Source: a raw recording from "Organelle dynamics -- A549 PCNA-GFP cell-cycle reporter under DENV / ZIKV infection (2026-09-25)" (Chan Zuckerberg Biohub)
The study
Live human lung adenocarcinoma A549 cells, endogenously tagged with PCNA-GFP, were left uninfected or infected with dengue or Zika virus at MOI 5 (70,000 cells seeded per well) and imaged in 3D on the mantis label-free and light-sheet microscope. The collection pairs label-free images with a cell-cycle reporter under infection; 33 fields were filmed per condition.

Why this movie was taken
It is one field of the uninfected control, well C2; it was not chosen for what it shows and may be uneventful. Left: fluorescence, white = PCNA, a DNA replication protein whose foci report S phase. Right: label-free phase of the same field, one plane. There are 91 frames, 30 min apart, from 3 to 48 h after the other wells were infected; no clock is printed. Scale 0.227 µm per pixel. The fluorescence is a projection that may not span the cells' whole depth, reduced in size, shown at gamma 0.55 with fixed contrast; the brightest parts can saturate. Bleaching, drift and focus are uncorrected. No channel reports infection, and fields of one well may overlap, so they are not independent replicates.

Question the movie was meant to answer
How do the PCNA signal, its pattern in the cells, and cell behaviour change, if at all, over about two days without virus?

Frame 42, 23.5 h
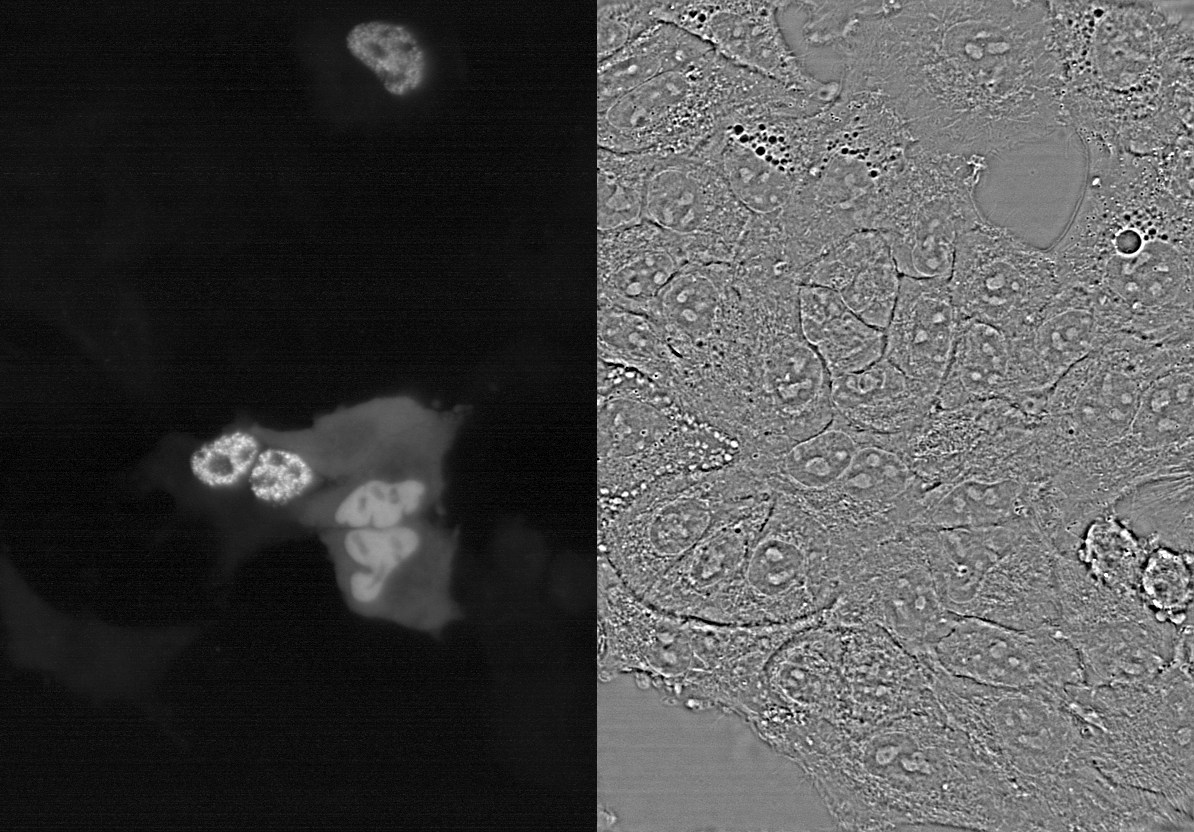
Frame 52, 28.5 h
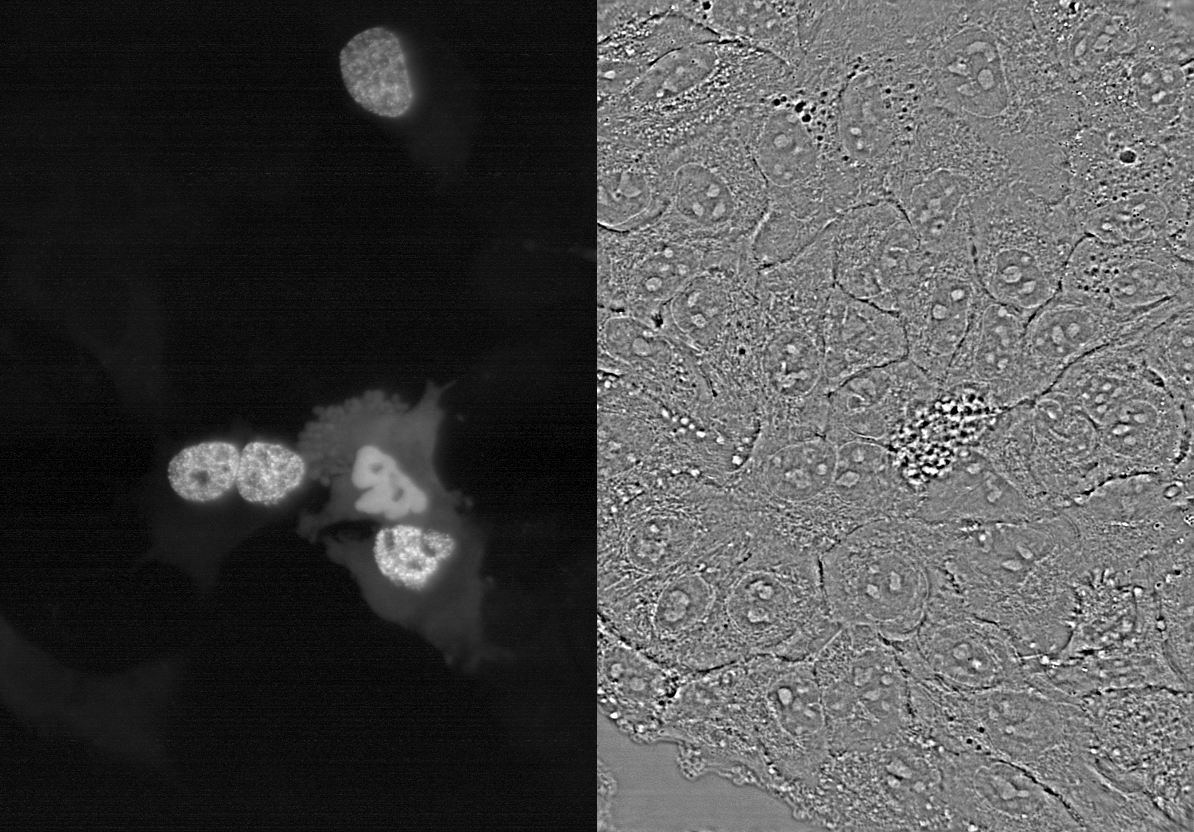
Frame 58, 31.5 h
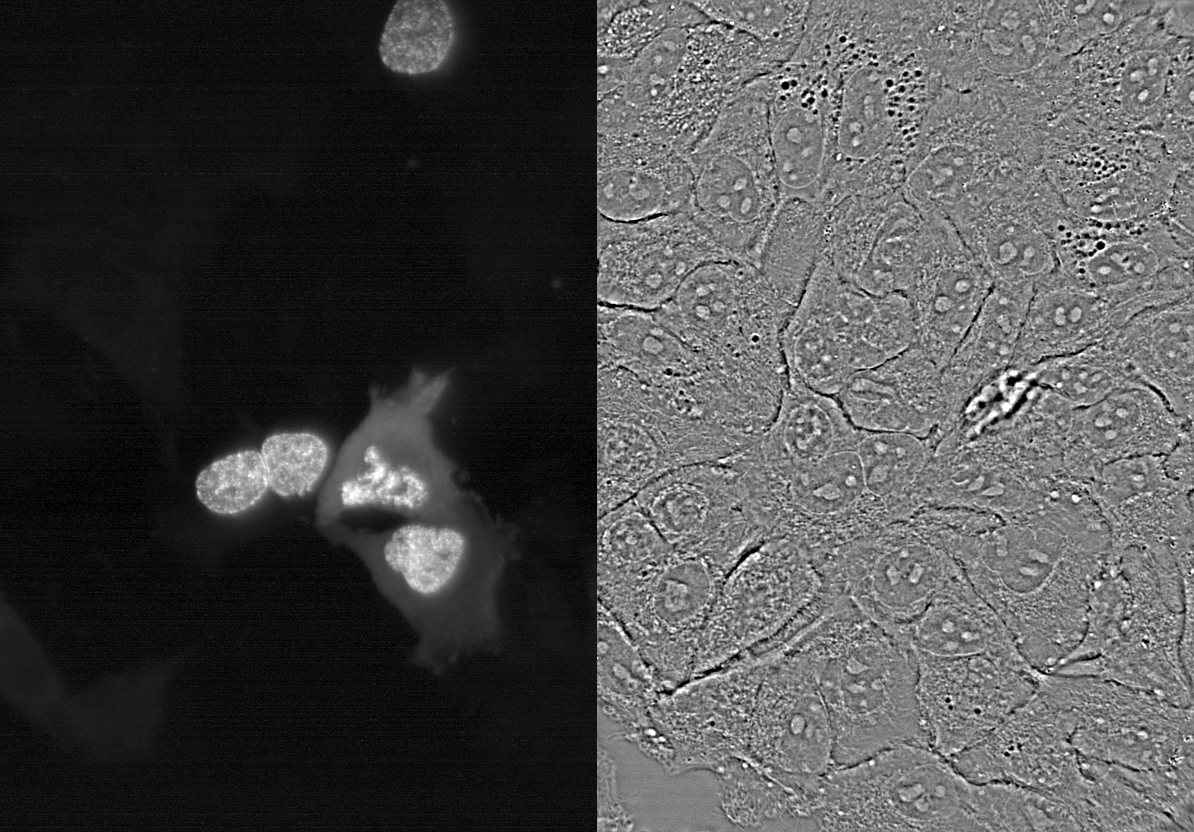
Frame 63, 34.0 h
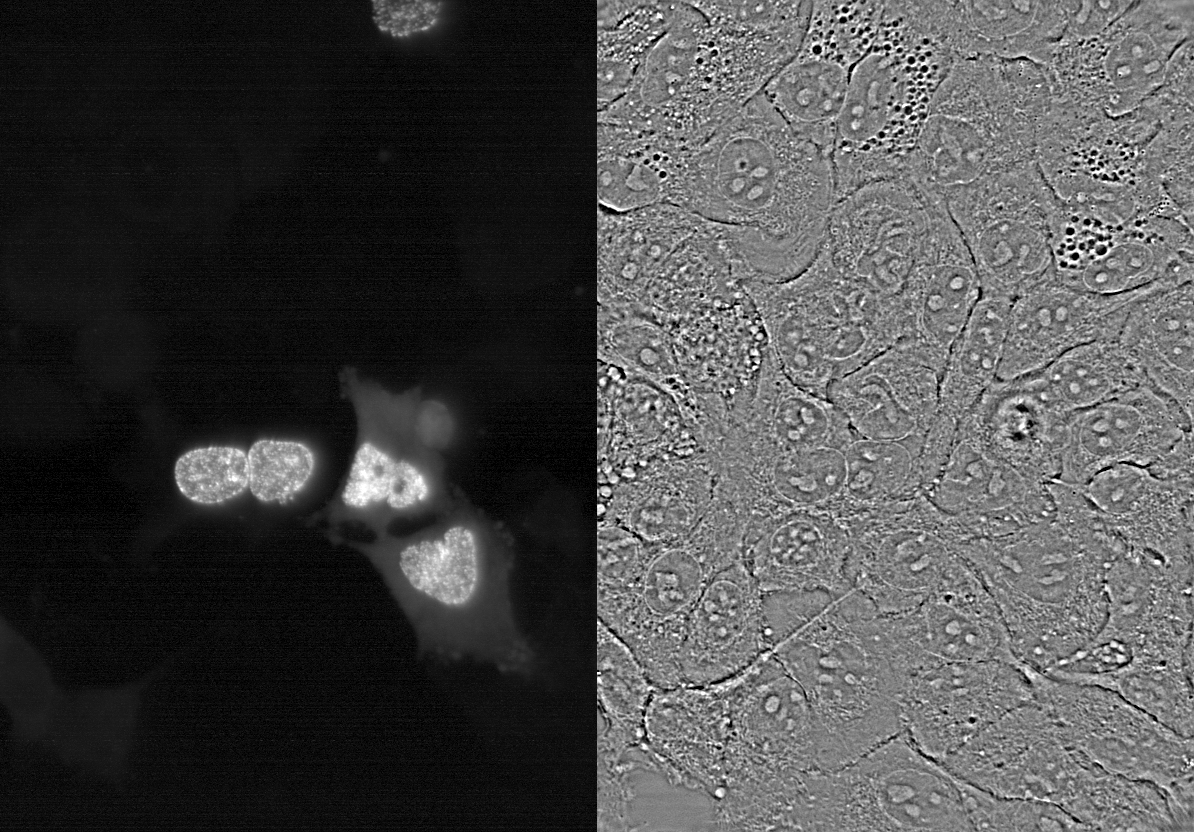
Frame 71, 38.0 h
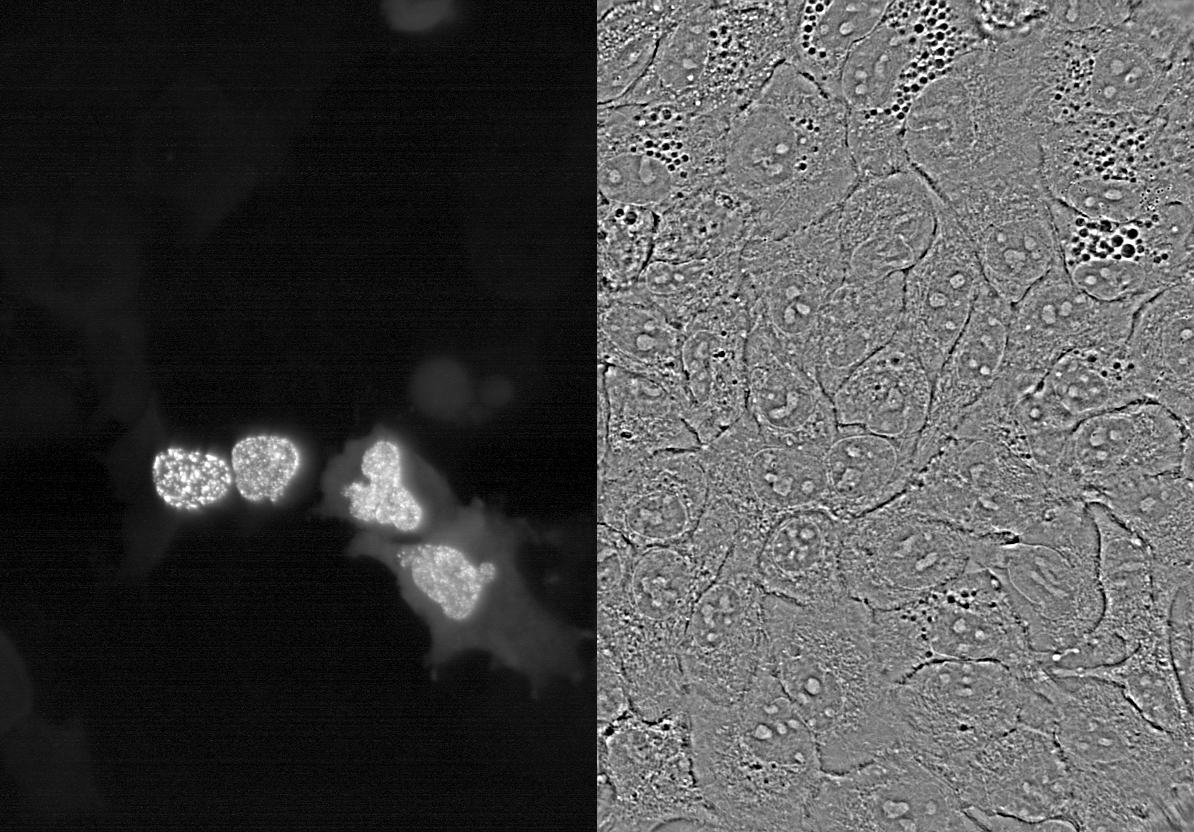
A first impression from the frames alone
A nucleus loses its PCNA to the cytoplasm just as the overlapping neighbour dies, then refills. Seen: from 28.5 to 30.5 h nuclear PCNA falls to about the cytoplasmic level while the cytoplasm brightens. The nucleus re-concentrates PCNA by about 32 h. The loss starts as the overlapping, nucleus-free neighbour blebs and collapses. Inference: contraction of the dying fragment may have ruptured the lobed nucleus mechanically, or the two cells may have merged or exchanged cytoplasm, adding PCNA to the survivor. Known: confined interphase nuclei can rupture and reseal. A rupture tied to a neighbour's death, in an uninfected epithelial sheet, is not explained by the background. It is one event, so coincidence is possible.

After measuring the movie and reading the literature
Lobed nucleus leaks PCNA for two hours, recovers
In one uninfected lung cancer cell a misshapen nucleus lost much of its replication protein PCNA to its own cytoplasm for about two hours and regained it as DNA replication began; a nucleus-free neighbour was dying beside it, but two other nuclei did much the same with no dying neighbour seen.

What cannot be settled comes first: there is no envelope, NLS or membrane marker and no raw stack, neighbour deaths were not counted systematically, and the neighbour-linked event is one of one. Mechanism and cause are inferred.

The observation holds for one nucleus. After the second tagged division (18 h) both daughters had lobed nuclei. One entered S phase at about 27 h. The other stayed bright until 28.5 h, then its N/C fell from 4.05 to 2.1 in one frame and to 1.3 by 30-30.5 h, while its cytoplasm doubled in brightness. The nucleus lost 492 units between frames 52 and 56; the surrounding region gained 588; the total stayed within 12%. The sister did not dim. This excludes bleaching, focus and simple overlap in the projection. Nucleoli persisted and the cell stayed flat, so it is not mitosis. Interphase envelope rupture with repair is the simplest account.

The projection limits the rest: it cannot show whether the neighbour lay over the nucleus, and integrated values from it only approximate cell totals. Outlines at frames 53-56 were drawn by hand.

The neighbour was nucleus-free from birth and began blebbing at frame 52, one frame before the leak. That fits mechanical damage, but the counts weaken it. Of three leaking nuclei found in six movies, one had a dying neighbour. The two others, in field_C_2_0070 of the same well, had none visible; one had just formed a bleb. In that nucleus the summed signal did not stay constant (473 to 296), and the other was judged by eye. When the leaked cell itself died beside its sister at 41 h, the sister's main nucleus kept its PCNA, though its bleb was dim. Coincidence is at least as good an account as causation.

In all three nuclei PCNA returned together with replication foci, in the main one 3.5-4 h after its sister. It could mean that loading onto chromatin helps draw PCNA back. But in both measured nuclei the signal between foci was already above the cytoplasm when foci appeared, so repair first and replication second is equally possible.

The record has no paper. Spontaneous rupture of blebbed nuclei within hours of mitosis is published, with repair in about 10 min (PMC13761373). New here is at most a longer PCNA loss ending at S-phase onset, and one association with a neighbour's death. A test: NLS and cGAS or BAF reporters with PCNA at 2 min steps, and neighbour ablation.

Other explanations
1. Fragment overlying an unchanged nucleus in the projection: about 3%. The nuclear signal itself fell 38%; added light cannot lower it.
2. Fusion or uptake of fragment PCNA: about 5%. Predicts a gain without nuclear loss; a separate rounded fluorescent body persists at frames 59-66. The measured region includes the fragment, so a small transfer is not excluded.
3. Regulated export or normal late-G1 dip: about 5%. The sister showed no dip at its S entry; in (b) only one of two nuclei dims.
4. Sublethal caspase or pore damage (the cell blebbed and shrank about 10 h later): about 7%, not excluded. Recovery and hours of replication foci argue against it.
5. Aborted mitosis: under 1%; no rounding, nucleoli persist.
6. For cause, spontaneous rupture of a misshapen nucleus coinciding with the neighbour's death: about 65%.

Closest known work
Nearest opened: PMC13761373 (passages). NLS-GFP time-lapse: blebs form mostly within 12 h of mitosis and lead to repeated nuclear ruptures; rupture and repair on the order of 10 min. Same: misshapen early-interphase nucleus, leak and refill. Differs: MEF and HT1080, NLS-GFP, much shorter than about 2 h (which at 30 min steps may be repeated ruptures). Left as new: only the long PCNA loss ending at S-phase foci in A549 (3 nuclei), and one temporal association with a neighbour's death.
PMC10329659 (opened, one passage): cell-cycle state affects envelope repair in glioblastoma under mechanical stress; no PCNA refill at S onset in that passage.
PMC8657813 (not opened, abstract): transient interphase ruptures from cytoskeletal compression.
PMC5527285 (not opened, abstract): the cell's own actomyosin causes dysmorphia and rupture.
PMC6658619 (not opened, abstract): dying Drosophila cells exert force through their own nucleus; no neighbour rupture stated.
Searches 26, 27, 32, 38 returned no neighbour-death-linked rupture or refill at S onset; they were few and abstract-only.

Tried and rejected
Automatic tracking with N/C-drop flags and unexplained track ends: it recovered the known event (frame 53 at 379,483); 122 flags over six movies were reviewed by eye, mostly mitoses, cytoplasm objects, edge exits or broken tracks. It undersamples faint nuclei, so it gives no rate. A middle nucleus in C_2_0027 faded gradually without clear leak and refill: not counted. The sister's bleb is dim at 77-78 and again at 83: possible local rupture, and 77 is the frame in which its neighbour died, but late-S foci deplete nucleoplasm then; not counted either way. Dengue movie: dying cells from about frame 67 while remaining tagged nuclei kept PCNA at six-frame sampling; contact not checked. No Zika movie opened. My earlier statement that foci appeared in nuclei still leaky is withdrawn, since a check does not support it for the two measured nuclei.

